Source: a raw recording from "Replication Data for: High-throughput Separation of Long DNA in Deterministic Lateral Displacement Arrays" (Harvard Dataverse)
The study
The authors push purified, stained DNA of different lengths through deterministic lateral displacement arrays, in which each pillar row is slightly shifted so that objects may be moved sideways depending on size. They vary DNA length, concentration, pressure and device and record where the DNA runs. There are no cells or enzymes; transport is passive.

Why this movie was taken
It is one of many recordings, each at one pressure. The file name links it to the low-concentration phage T4 DNA series (166 kbp, 2.3 µg/mL, 5x TE with 3% beta-mercaptoethanol, plus Pluronic); the purpose of this close-up is not stated. It shows the array outlet region at 3000 mbar, mean speed in the gaps about 29 mm/s, flow inferred bottom to top. Grey is widefield fluorescence of YOYO-stained DNA; the round pillars (pitch about 18 µm, gaps 2.8 µm) are unstained. 100x, about 0.16 µm/pixel (inferred). 220 consecutive frames, 101.7 ms apart, 3.76 to 26.05 s of a 30 s recording; when flow started is unknown. With 100 ms exposures moving DNA is blurred, and apparent pattern motion may be aliased. Lightly smoothed, fixed contrast, gamma 0.7.

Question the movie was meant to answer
How is long DNA at low concentration distributed among the pillars near the outlet at this pressure, and does this change over time?

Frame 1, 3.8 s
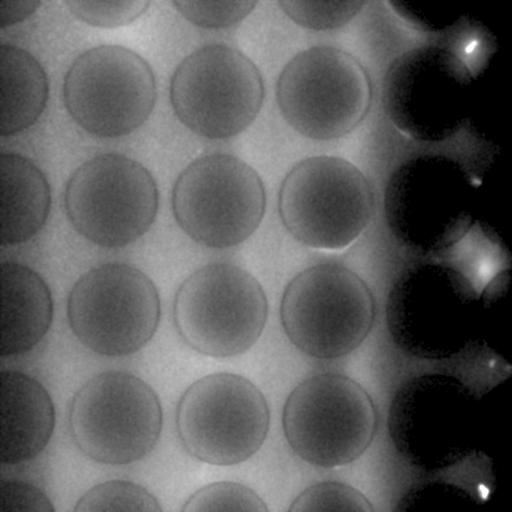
The system is a dilute solution of phage T4 DNA driven through a pillar array. Each 166 kbp molecule is a flexible chain roughly 60 µm long if fully extended, but a coil only a few micrometres across at rest, comparable to the 2.8 µm gaps. In deterministic lateral displacement, small objects follow the streamlines on average, while larger ones are bumped along the tilted pillar columns. Fast flow can stretch and deform DNA, so its effective size is not fixed. The recording probes where the DNA leaves the array at high pressure, and whether that distribution holds.

Here the DNA is distributed unevenly: it fills the inner lanes as a nearly even haze, fades beyond the third complete column, and is sparse in the margin. The columns lean slightly away from that margin downstream, so bumping would fit, but the sample is fed in beside DNA-free buffer, so the boundary could also be inherited from the inlet. Beyond the fourth column the geometry changes: the next column almost touches it, whereas other gaps are about 2.9 µm, leaving sheltered pockets that open mainly toward the stream.

At about 29 mm/s a molecule crosses many pillars per exposure, so the haze is a time average. Some DNA is held: thin arcs lie on upstream pillar faces, probably hooked chains, and compact spots in the pockets are probably adsorbed or entangled DNA.

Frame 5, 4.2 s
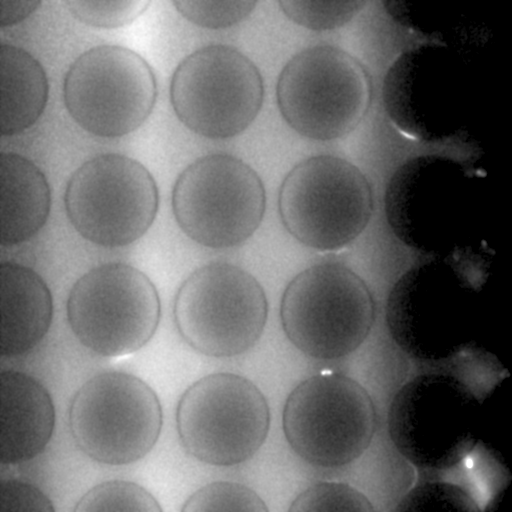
The DNA keeps its lateral sorting while individual chains are caught and released within fractions of a second. The filled lanes and depleted right margin keep their boundary, so the separation is steady over 0.4 s. Within the filled zone, the haze thickens along the lane between the first two complete columns by 4.2 s, probably because a more DNA-rich stretch of solution is passing; it is too early to call this a lasting change.

On upstream pillar faces, where flow stagnates, arcs appear and vanish between exposures. On one, a wavy strand at 3.9 s is replaced by a compact spot for two frames, then nothing, perhaps a chain collapsing before it is swept off. Another spot stays for three frames behind a pillar, in its sheltered wake.

In the margin, diffuse DNA briefly fills the diamond-shaped pockets between pillars, possibly by local recirculation. Most compact spots there shift or disappear, so firm adsorption, suggested earlier, now looks unlikely for them.

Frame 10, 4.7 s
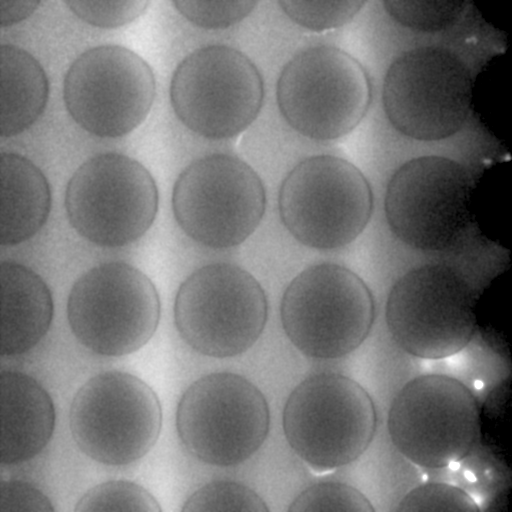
The DNA now spreads sideways into the depleted margin, so the boundary that looked steady until 4.2 s does not hold. From about 4.4 s the lane beyond the third complete column fills, and by 4.7 s haze surrounds the next column and reaches the one after it. The lanes on the far side do not brighten with it, which argues against a lamp change. The central surge peaks near 4.3 s and then subsides, supporting a passing DNA-rich stretch.

At the upstream end of the margin, compact DNA spots multiply, and three nearly hold their places from 4.5 to 4.7 s, far longer than free flow allows. They are probably entangled clumps lodged or circulating in slow pockets, so retention there is likelier than I suggested. DNA gathers in the next pocket downstream too. Perhaps this build-up diverts flow and widens the stream, though a fluctuation arriving from upstream could do the same.

The spot sheltered behind a pillar stretches into a streak at 4.4 s, drifts off and is gone by 4.6 s, so it was held only briefly.

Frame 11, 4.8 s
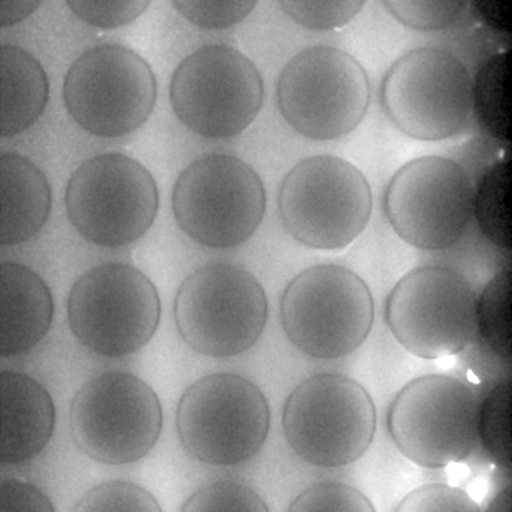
The DNA stream widens by about one lane within a single exposure. Haze now fills the lane between the third and fourth complete columns along its whole visible length, about 60% brighter than one frame earlier, and surrounds most of the fourth column. The pockets beyond are still dimmer but already about three times brighter than before. The inner lanes hardly pay for this: the lane between the first two columns loses less than a tenth, continuing a decline since 4.3 s, and the next lane gains slightly. Most of the DNA on this side is therefore added, rather than moved over from the lanes in view.

At about 29 mm/s, solution crosses this field in roughly 5 ms, so a change arriving from upstream would look simultaneous everywhere, as it does. The lane is already full at the upstream edge of view, which weakens my idea that the visible clumps divert the stream; probably the edge of the DNA-rich solution moves before it gets here.

The clumps themselves grow: separate spots in the most upstream margin pocket give way to two large, saturated patches, probably by merging or capturing passing chains. Elsewhere, the earlier arcs are gone and a new one lies on a third-column pillar's upstream face, so capture there remains brief.

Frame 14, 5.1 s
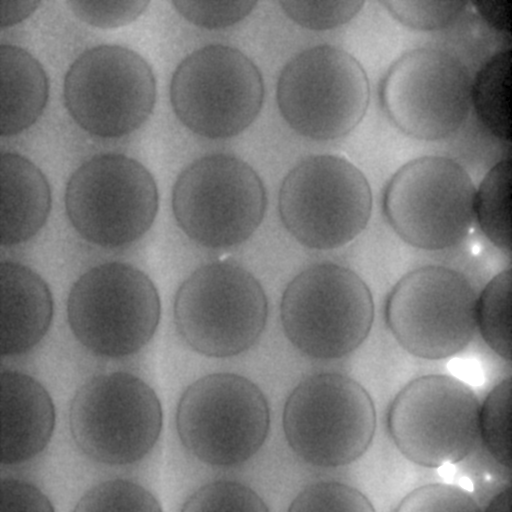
The DNA stream keeps its new, wider footprint and fills the margin further, while the load in the lanes begins to fall. The lane between the third and fourth complete columns brightens further downstream at 4.9 s, then fades but stays about level with the inner lanes. The lane between the first two columns recovers briefly at 5.0 s and drops again by 5.1 s. The pockets beyond the fourth column keep brightening and peak at 5.0 s, so they lag the neighbouring lane that feeds them by about 0.1 s, as expected for sheltered fluid.

The margin clumps exchange DNA quickly. The most upstream patches merge at 4.9 s and then shrink; the next pocket loses one clump at 4.9 s, then holds an elongated one that becomes a large saturated mass by 5.1 s. A third pocket downstream gains a clump at 4.9 s, which stays nearly in place while shrinking. DNA may be shed from one pocket and recaptured in the next, but the column beyond almost touches the fourth one, so passage there would be tight, and fresh arrivals from the lane would look the same at this frame rate. Retention is local and leaky.

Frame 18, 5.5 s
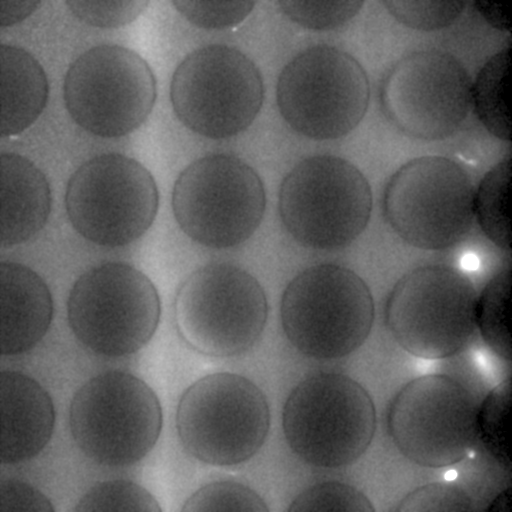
The DNA supply now thins across most lanes and is concentrated in the lane between the first two complete columns. By 5.5 s that lane stands out as a dense band along its whole visible length, while the haze elsewhere weakens, most clearly around the outer columns. Because this lane does not dim with the others, a lamp change is unlikely. Diffuse DNA still surrounds the fourth column, so the stream has not returned to its first boundary; the densest part has swung back inward, supporting fluctuating supply from upstream.

In the margin, the saturated clump creeps into the narrow space between two successive fourth-column pillars by 5.4 s, then fades to a diffuse patch. It shifts roughly 6 µm in 0.3 s, about a thousand times slower than the mean gap flow, so it is probably an entangled mass in sheltered fluid, finally dispersing or breaking up. One pocket downstream, a diffuse glow at 5.2 s gives way to a compact clump from 5.3 s that holds nearly still, a further sign of local capture. Clumps thus persist while the surrounding haze falls.

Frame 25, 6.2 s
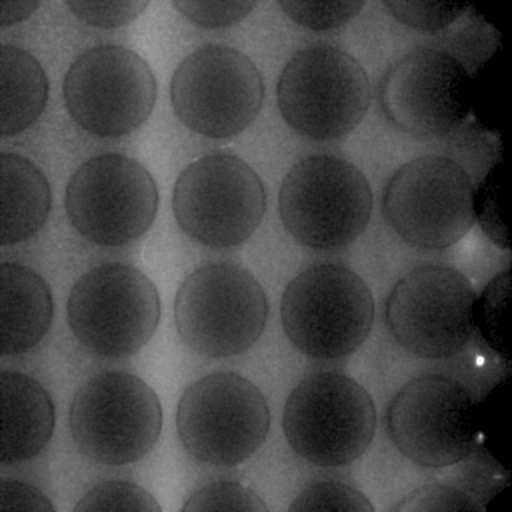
The DNA stream is retreating from the margin as its overall load falls. After spreading more evenly across the lanes at 5.6 to 5.8 s, the haze weakens from 6.0 s; by 6.2 s the pockets beyond the fourth column have darkened most, while the lane between the first two columns remains densest. A lamp dip could add to the general dimming but not to this lateral contraction, so a sparser, narrower supply is likelier.

The clump I described as dispersing at 5.5 s probably survived: a compact mass occupies the same narrow space at 5.6 s, resolves into two spots, shrinks to one trailing a thin strand at 6.0 s, and is gone by 6.1 s. This suggests loss of DNA chain by chain. The largest margin mass deforms and recompacts before becoming a faint patch at 6.2 s, whereas a new upstream clump holds from 5.8 s. Retention thus continues as supply falls, but each clump lasts only briefly. A long strand draped around a pillar at 6.1 s is gone one frame later.

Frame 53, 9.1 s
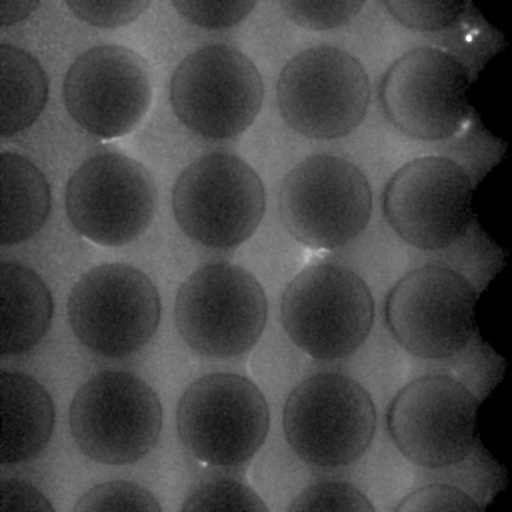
The edge of the DNA stream keeps moving, but the overall load does not come back. The margin empties most completely at 6.8 s, then haze returns and by 9.1 s surrounds the fourth column and enters the pockets. The inner lanes, however, fall to about half their 4.8 s signal by 7 s and stay level, so supply has probably thinned lastingly, although a dimmer lamp would look similar. The lane between the first two complete columns stays densest through 8.5 s; by 9.1 s it is nearly level with the others.

Large-scale capture now also occurs within the main stream. At 6.7 s a saturated DNA mass sits on the upstream face of a second-column pillar, with arms trailing downstream around both sides, as expected for hooked, entangled chains under drag. It holds far more DNA than the earlier arcs, probably many molecules, yet is gone one frame later. At 9.1 s a smaller branched tangle sits between two third-column pillars, and strands wrap first-column pillars.

One margin pocket fills at about 7.6 s, nearly empties by 7.9 s, holds a mass again at 8.1 s and loses it by 8.2 s. A compact clump, if it is the same one throughout, creeps about 5 µm downstream between 7.6 and 9.1 s, again suggesting leaky retention.

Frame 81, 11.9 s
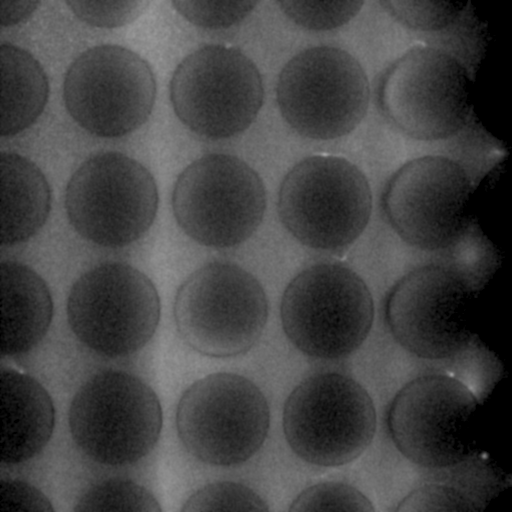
The DNA encircles a whole pillar for a moment. At 9.2 s large masses sit on the upstream faces of two successive first-column pillars, with an arm around the flank between them. One frame later a bright, sharp ring closes almost completely around the pillar just downstream, and by 9.4 s only an arc remains on the next one. Drag could be pulling one entangled body from pillar to pillar, but a body set free would cross the view in milliseconds, so separate captures are equally possible. Another tangle loads the most upstream first-column pillar at 9.7 s and is gone a frame later. At 11.0 s a crescent on a pillar at the downstream edge of view is equally brief.

The stream edge flickers throughout: haze reaches well past the fourth column at 10.0 and 11.7 s, but the margin is dark at 9.8 and 11.3 s. The lane between the first two complete columns is nearly always densest and does not follow these swings in either direction, so lane supplies probably vary partly independently.

One margin pocket holds a mass from 10.9 to 11.2 s. At 11.2 s DNA also glows just beyond the near-closed gap downstream, and at 11.3 s only that next pocket is loaded, compatible with a clump squeezing through.

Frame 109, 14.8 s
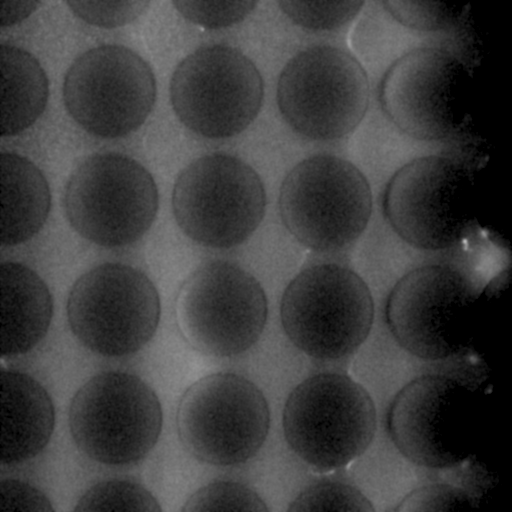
The main stream repeatedly captures large tangles and loses them within about 0.1 s. At 13.0 s a saturated mass lies between two second-column pillars, with DNA drawn around the flanks of both; at 13.7 s the same pair holds an S-shaped mass that runs along opposite flanks of the two pillars. At 14.5 s a tangle pulls around one flank of a first-column pillar. Each is gone or only a faint glow one frame later, so hooking is frequent but drag soon overcomes it. The second-column pillars also glow with varying strength, suggesting mobile out-of-focus DNA.

Single-chain hooking is clearest at 13.3 s: a strand lies across a third-column pillar's upstream face, and another piece trails from its downstream side. If joined around the flank, they span a length one extended T4 molecule could cover. Neither piece keeps its place in the next frame.

The lane between the first two complete columns remains densest at most moments, while margin haze comes and goes on its own schedule: it thickens at 13.0 and 14.4 s and is almost gone by 14.8 s. Lane supplies probably vary partly independently. In one margin pocket, a compact clump at 14.5 s is replaced by a large diffuse mass by 14.8 s, so capture can be rapid.

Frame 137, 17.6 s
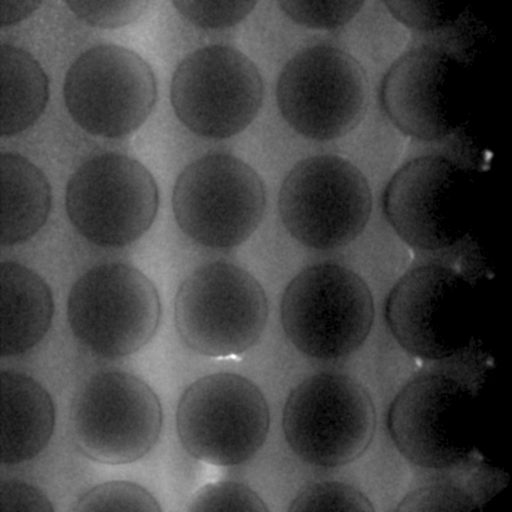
The DNA supply to the margin pulses without its core changing in step. Haze fills the pockets beyond the fourth column at 15.5 to 15.8 s, drops to almost nothing at 15.9 s, returns from 16.2 s with a brief thinning at 16.6 s, and fades to almost nothing again by 17.6 s. The lane between the first two complete columns stays denser than the others at nearly every moment, supporting partly independent lane supplies.

The main stream captures DNA on several scales. At 15.7 s a saturated mass covers a first-column pillar's upstream face, with an arm drawn around only one flank and into the gap downstream; probably many entangled chains are being pulled off by drag. Only a faint glow is left one frame later. By 17.6 s a bright strand lies across a second-column pillar's upstream face, with a blurred mass one pillar upstream.

One margin pocket repeatedly loads and empties, holding large masses at 15.2, 15.7 and 16.7 s but little at 16.2 s, so its geometry probably favours capture. A compact mass there drifts downstream from 16.8 to 17.1 s and turns diffuse at 17.2 s; by 17.4 s the next pocket downstream holds a mass instead, compatible with shedding and recapture.

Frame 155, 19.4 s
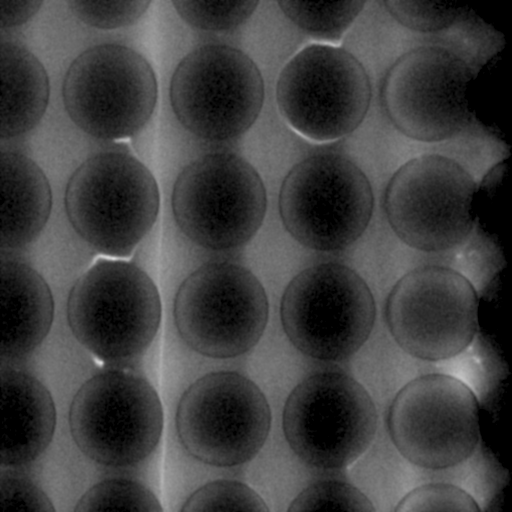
The DNA stream is still swinging in and out of the margin: haze fills the outer pockets at 17.9 s, withdraws by 18.2 s, is still sparse at 19.1 s, and returns by 19.4 s with a new bright mass beside the fourth column. At 17.7 s a tangle on the most upstream second-column pillar's upstream face sends an arm around one flank only, and is gone a frame later. Defocus at 18.5 and 18.8 s hides strands and clumps, so their absence there is not release, and the focal plane afterwards differs from the earlier one, darkening the pillars.

By 19.4 s, chains are hooked and drawn taut. One strand follows a third-column pillar's upstream face, flank and downstream side, then crosses toward the next pillar. That path is roughly 40 µm, within one stretched T4 molecule's reach. Similar strands bridge first-column pillars. None was evident at 19.1 s, so capture was probably rapid, though refocusing may also have revealed them.

The dense lane now contains a sharp thread running through the whole view, about 80 µm. A single T4 chain is too short, so it is probably a narrow stream of moving DNA, perhaps shed from upstream, or joined chains.

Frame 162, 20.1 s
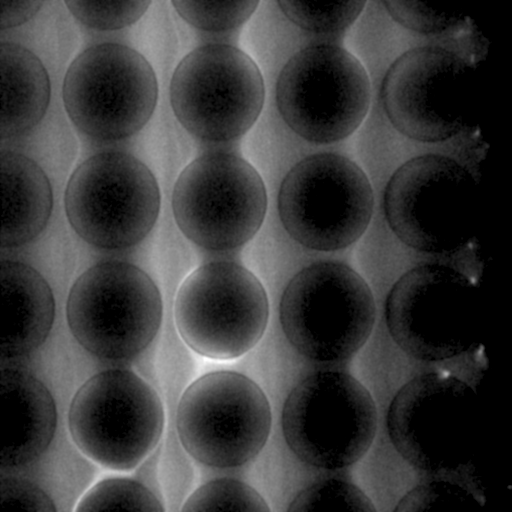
The captured DNA now appears to feed the stream. At 19.8 s a saturated mass sits on the upstream face of a first-column pillar, and a bright sheath runs from it along both flanks of every pillar downstream. By 19.9 s the mass is gone, and the sheath survives only as a fainter trace along the flanks facing away from the margin. A mass loads the next pillar downstream at 20.0 s, and by 20.1 s another sits on a second-column pillar, with brightened lanes beyond it. Drag probably strips chains from each tangle into streamlines split around the pillar, and the mass itself is lost within about 0.1 s.

This favours my moving-stream reading of the 19.4 s thread. It was straight in mid-lane, then at 19.5 s hugged the first-column flanks in a wavy path, as a streamline closer to the pillars would. Chains entangled end to end remain possible.

The margin empties again by 20.1 s, leaving small compact spots in its pockets while the inner lanes are dense, so retention there outlasts the supply.

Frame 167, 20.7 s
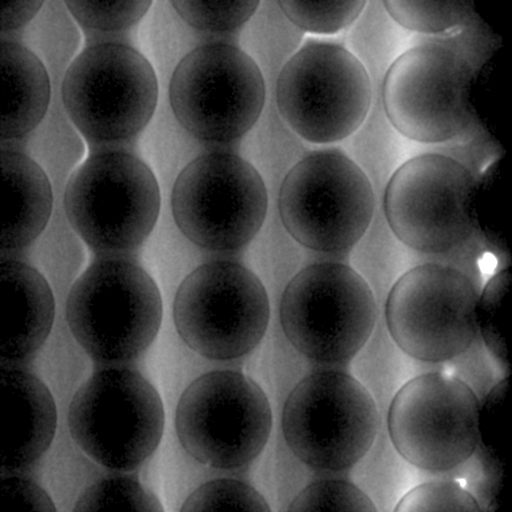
The DNA stream swings back into the margin, and one pocket captures a large mass as it does. The outer pockets stay dark through 20.4 s, begin filling by 20.5 s and are widely hazy by 20.7 s. Over the same time, faint patches in one pocket give way to a bent strand, a compact clump and then a larger saturated mass, probably as arriving chains entangle with DNA already held. The clump one pocket upstream keeps its place but turns diffuse by 20.7 s, through loosening or defocus.

Dense streams form and move within single lanes. At 20.6 s a bright sheath hugs the third column's margin-facing flank along the whole view; by 20.7 s it is gone and the lane is brightest beside the fourth column, so the stream probably shifted sideways. The sheath already exists at the upstream edge, as did bright bands flanking the second column at 20.4 s. Visible tangles therefore cannot be the only source, as 20.1 s may have implied; DNA held further upstream could contribute.

Strands hooked on third-column pillars at 20.7 s show brief capture continuing.

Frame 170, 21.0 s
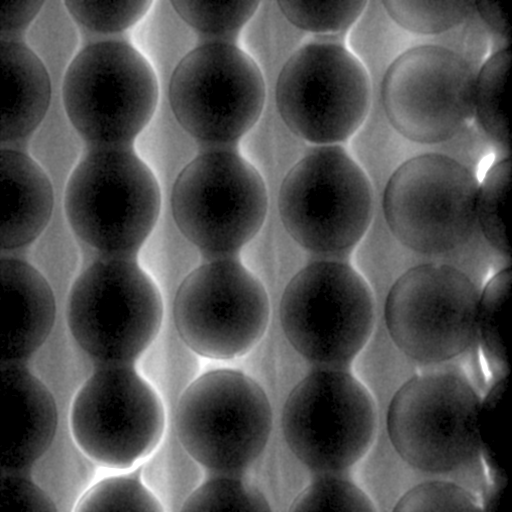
The DNA may be handed over from one margin pocket to the next. The saturated mass stretches along the flow by 20.8 s. At 20.9 s bright pieces lie on both sides of the near-closed outer gap, and by 21.0 s the main mass is about one pitch downstream. An entangled clump could have squeezed through, but no DNA is visible inside the gap itself, which is too narrow to resolve. Two separate clumps, or a detour through the neighbouring lane, therefore remain possible. Elongated pieces line the outer lane further upstream too.

In the main stream, capture and stripping resume. The same second-column pillar is coated on its upstream face at 20.8 and 21.0 s, with bright sheaths downstream at 20.9 s. By 21.0 s a large mass drapes a first-column pillar, with arms around both flanks, but downstream the brighter sheath follows only the margin-facing flanks. Drag probably pulls chains mainly from one arm. The sheath tracks the leaning column, as bumping would, but five rows are too few to establish this.

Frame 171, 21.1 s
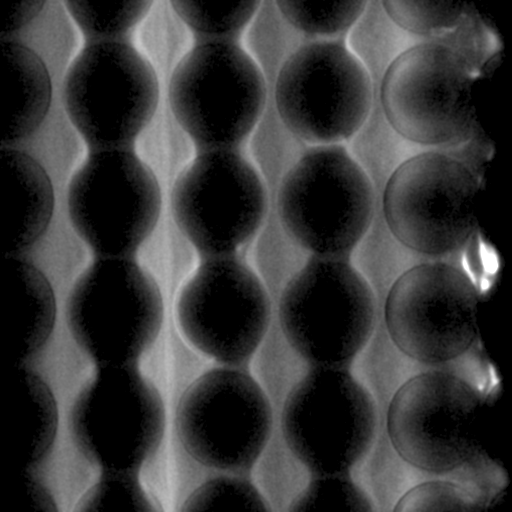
The tangle draping the first-column pillar has let go, and the bright sheath along the margin-facing flanks downstream vanishes with it. This supports the sheath being DNA stripped from that mass, and weakens the bumping reading I offered at 21.0 s. DNA now fills the lane between the first two complete columns more evenly, with a thin straight stream down the middle.

The second-column pillar also loses its saturated upstream coat, but a strand still curves from its upstream face around the flank away from the margin. Drag probably removed most of the chains and pulled the remainder around one side; the visible path is short enough for a single T4 molecule. Strands between third-column pillars stay put, so release is not uniform.

In the margin, the downstream clump is gone, leaving only diffuse DNA in that pocket. One pitch upstream, a large looped mass appears where there was only a small piece, either by capture of DNA shed from the pocket before it or by fresh arrivals.

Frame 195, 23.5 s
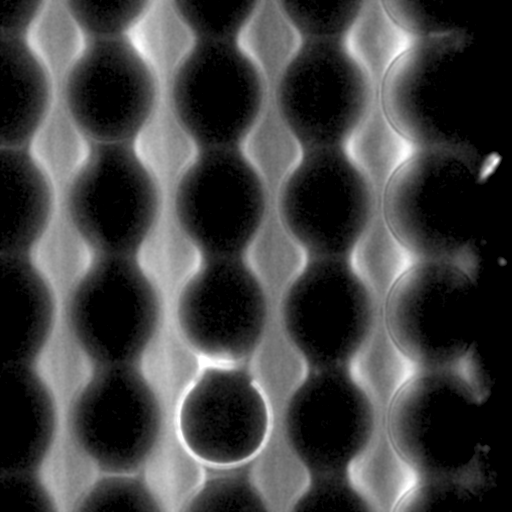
A DNA strand is now hooked around almost an entire second-column pillar. It appears faintly at 23.3 s, is complete by 23.4 s, and at 23.5 s follows the upstream face and both flanks, staying sharp throughout the exposure while free DNA blurs. One arm ends at the pillar's downstream shoulder; the other appears to reach DNA on the next pillar's upstream face. Drag probably pulls both arms taut, with near balance slowing release. The ring alone is roughly 40 µm, within one stretched T4 molecule's reach, though its brightness may mean several chains.

That next pillar is the one coated around 21 s. DNA of changing shape lies on it in most frames from 21.5 to 22.6 s, is not evident at 22.7 s, and is back by 22.8 s, so it is a favoured site where chains are lost and replaced quickly. A first-column tangle at 21.6 s, with an arm around one flank, is much shorter-lived.

The stream edge keeps pulsing: margin haze is strong at 21.8, 22.5 and 23.0 s, weak at 22.1 s, and almost gone by 23.5 s, while the lane before the fourth column stays filled. By then only one compact, bright clump remains in the pockets, beside fainter remnants.

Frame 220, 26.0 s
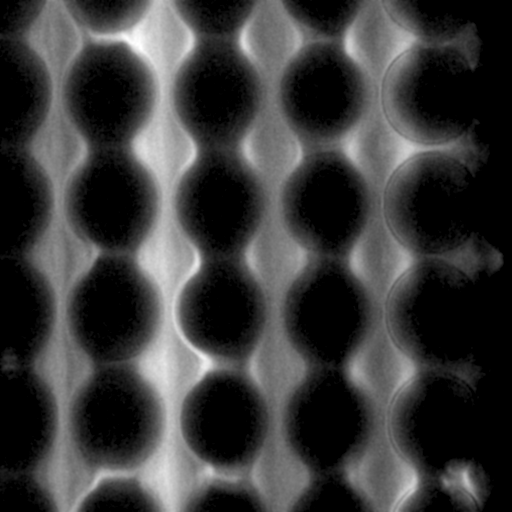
The hooked DNA ring holds for about a second and then lets go quickly. It keeps almost the same path and brightness from 23.4 to 24.1 s, an unusually long hold here, dims to less than half by 24.3 s and is gone by 24.4 s. A steady plateau followed by loss within about 0.3 s fits a nearly balanced set of chains that slides off once one arm starts to win; the dimming on the way suggests several chains leaving in turn. At 24.0 and 24.1 s DNA also wraps the next pillar downstream, so the ring may already have been feeding it.

That downstream pillar keeps capturing, but in separate bursts. A short band lies on its upstream face at 24.7 s and is absent a frame later; nothing substantial precedes the saturated mass at 25.2 s, which shrinks to a thin strand one frame later, and the pillar ends with a strand drawn around the flank away from the margin.

Margin haze is strong at 23.9 and 24.7 s, weak at 24.3 and 25.2 s, back at 25.5 s and weak at the end, while margin pockets load and lose clumps. At 26.0 s the lane between the first two complete columns is densest. The uneven distribution thus persists, with a fluctuating edge and no trend over this interval.

